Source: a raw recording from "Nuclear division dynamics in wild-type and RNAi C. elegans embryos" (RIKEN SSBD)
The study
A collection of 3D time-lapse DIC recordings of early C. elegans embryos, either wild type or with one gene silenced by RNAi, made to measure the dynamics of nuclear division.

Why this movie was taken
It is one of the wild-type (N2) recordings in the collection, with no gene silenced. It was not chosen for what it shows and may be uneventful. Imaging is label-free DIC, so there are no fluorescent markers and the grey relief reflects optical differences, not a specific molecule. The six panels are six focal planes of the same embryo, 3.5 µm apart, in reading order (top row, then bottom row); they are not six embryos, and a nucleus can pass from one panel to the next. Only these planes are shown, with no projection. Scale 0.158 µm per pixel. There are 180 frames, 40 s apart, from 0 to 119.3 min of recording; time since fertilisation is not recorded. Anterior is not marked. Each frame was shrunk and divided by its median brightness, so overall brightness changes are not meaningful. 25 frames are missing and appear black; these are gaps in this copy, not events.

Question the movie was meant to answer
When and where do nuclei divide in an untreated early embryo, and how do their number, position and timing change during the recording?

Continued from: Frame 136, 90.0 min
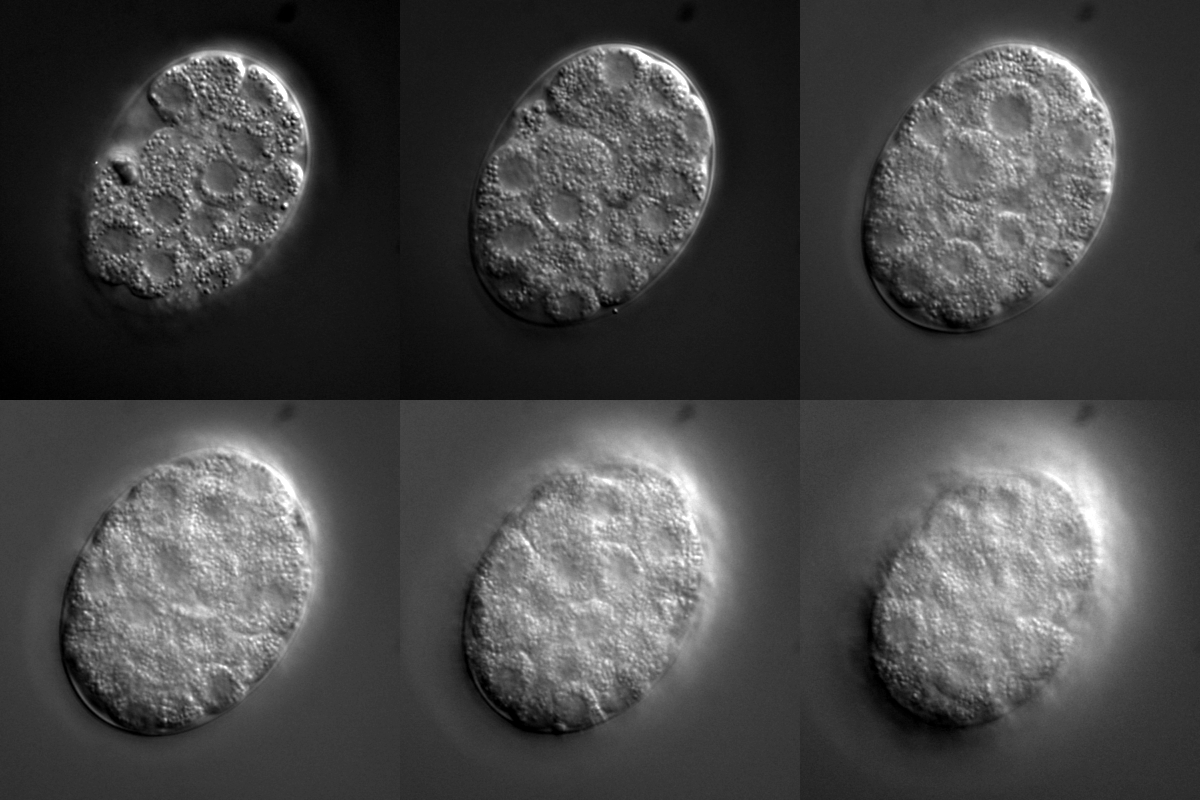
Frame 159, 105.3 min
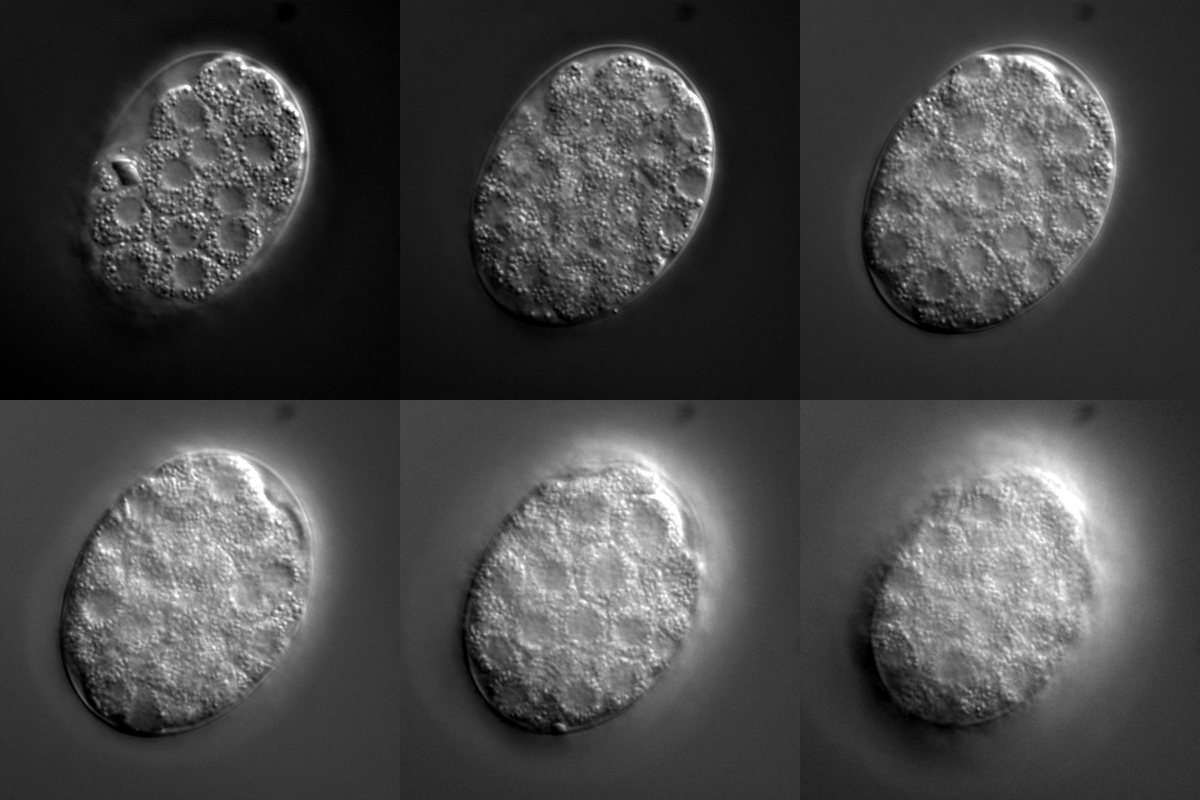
The two presumed E daughters have divided after moving inward, while the AB cells around them stay in interphase. The more anterior E nucleus, already soft-edged, lost its outline by about 91 min. The posterior one followed at about 95 min, and only smaller nuclei now occupy that middle region. E divided near 53 min, so this cycle lasted about 40 min, close to the 42 min measured for Ea and Ep in wild type, where the kinase WEE-1.1 holds back their mitosis (PMC4152275). Small shallow nuclei now lie above the former E territory, supporting closure over it, although the four E granddaughters cannot be identified individually.

The presumed MS granddaughters divided at nearly the same time. The central ventral nucleus elongated from 92.6 min and an anterior-ventral one became a rimless spindle zone by 95.3 min; both were gone by 97.3 min, when new boundaries crossed their territory. This is roughly 24 minutes after the MS daughters divided, so MS cells keep a much shorter cycle than their E cousins.

Most AB nuclei are crisp and round again, with no new synchronous breakdown about 20 minutes after the last one. Posterior cells have drawn away from the shell, perhaps as gastrulation compacts the embryo.

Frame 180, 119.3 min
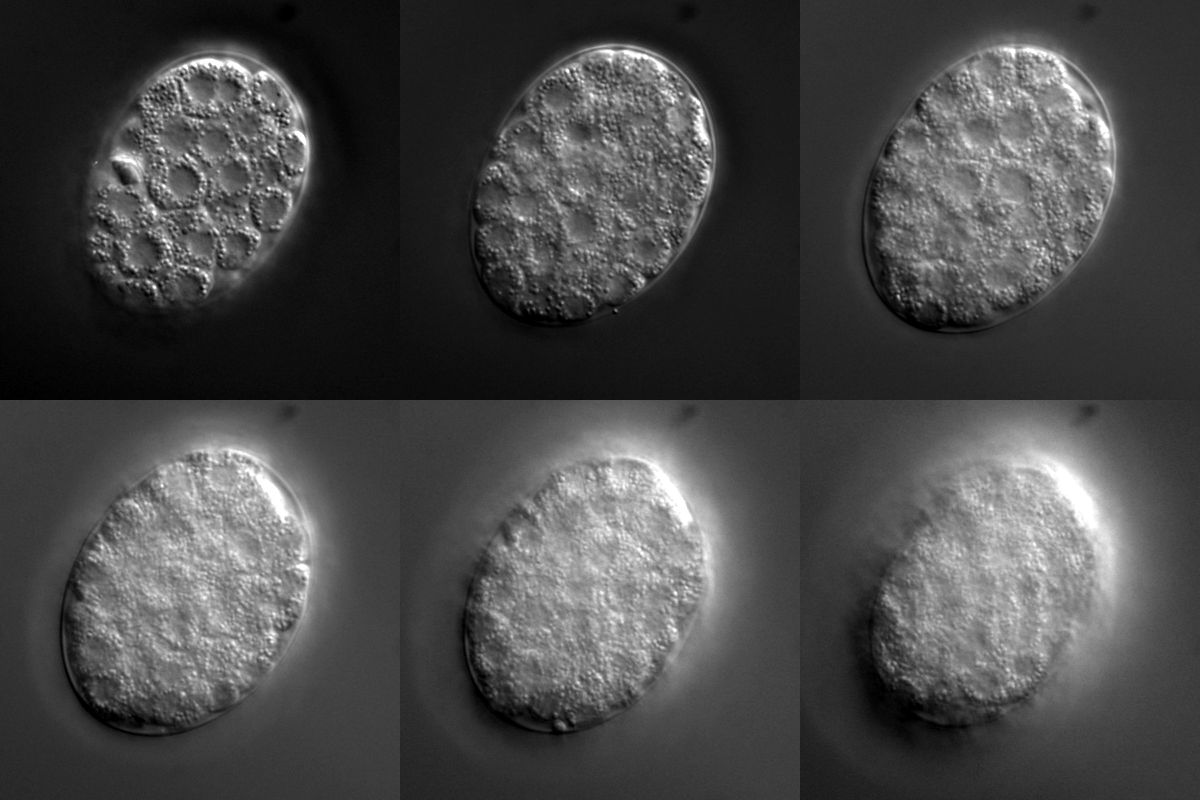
The AB lineage has gone through another fairly synchronous division round, probably from about 32 to 64 cells. Most AB nuclei were still round and crisp at 108.0 min, but many had faded into diffuse smooth areas by 112.0 min. At 114.6 min clefts and a rounded cell marked cytokinesis at the anterior-dorsal edge, and smaller nuclei filled the superficial cells by 117.3–119.3 min. The gap since the last AB round is roughly 27 minutes, continuing the lengthening from about 17 and 24. In wild type, this slowing accompanies smaller cell size and growing zygotic control.

Several shallow nuclei, including a large central one, stay intact and are probably MS or C descendants on slower clocks. A cluster of about four nuclei in the third plane also persists; these could be E granddaughters, but their ancestry was not followed.

The posterior gap in the shallowest plane has closed, so the earlier withdrawal from the shell was transient, not lasting compaction. The recording ends with probably 80–90 cells, though deep nuclei are too obscured to count.

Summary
The untreated zygote converts one fertilised cell into lineages with separate division clocks. Its pronuclear envelopes broke down by about 1.3 min, and an off-centre furrow produced a larger AB and smaller P1 by 5.3 min. AB entered mitosis first (about 14.7 min), and P1 followed about two minutes later, giving four cells at 19.3 min. ABa and ABp then divided together at 28–31 min, EMS by 34.7 min and P2 by about 38 min.

AB descendants kept dividing in waves that began near 44, 61, 85 and 112 min. Between the first two, MS split by 52 min, E by 53.3 min and C at about 56 min; P3 divided last, by 64.6 min. The presumed MS daughters divided near 72 min and C daughters near 80 min. The presumed E daughters moved inward by 84–87 min and entered mitosis only at about 91 and 95 min, as gastrulation predicts. Known mechanisms fit this order: PAR polarity makes sister cells unequal, mitotic activators favour AB, WEE-1.1 delays the E daughters, and dynein-driven pulling and cell contacts orient spindles; none was measured here. The recording ended with a rough estimate of 80–90 cells.

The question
The movie answers clearly through eight cells and partly thereafter. Nuclei went from one central area (0.0 min) to four cells (19.3), seven (36.7), eight (38.7), about 12 (48.0), about 15 (57.3) and probably 26 (78.0). They typically re-formed beside a new boundary, moved inward in their cells and enlarged before dividing again. AB rounds lengthened from roughly 13 min early to 16–17, then 24 and 27 min, and MS, E, C and P descendants lagged behind. The 62.6 min frame shows this asynchrony: MS and E nuclei stay crisp while AB cells divide. Missing frames, obscured deep nuclei and partly followed ancestry limit later counts and identities.

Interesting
1. At 30.0–31.3 min, the dividing ABa and ABp pairs skewed rapidly and a granule-poor lobe appeared beside EMS, then filled with granules. Chiral cortical flow could drive the skew, as measured in these cells in other work (PMC7394549), and the lobe could be a bleb. I am confident of the movement, but not of its cause or handedness. Myosin and membrane markers, with myosin or formin depletion, would test it.

2. The presumed E daughters moved about 3.5 µm inward with intact nuclei, then entered mitosis roughly 39–43 min after E had, against about 20 min for the MS daughters. Their long interphase might protect internalisation from mitotic rounding. However, wee-1.1 mutants shorten this cycle to about 32 min without harming embryogenesis (PMC4152275), so the full delay is not essential. I am confident of the sequence and unsure of its purpose. Lineage tracing with a myosin marker in embryos whose E daughters divide early would test this dependence.

3. At 38.7–42.7 min, the two ABa daughters shifted in opposite directions through depth while other nuclei held their planes. This could reflect left–right rearrangement or pressure from spreading MS. I am confident of the shift and unsure of the cause. Membrane-labelled 3D tracking and MS ablation would distinguish them.

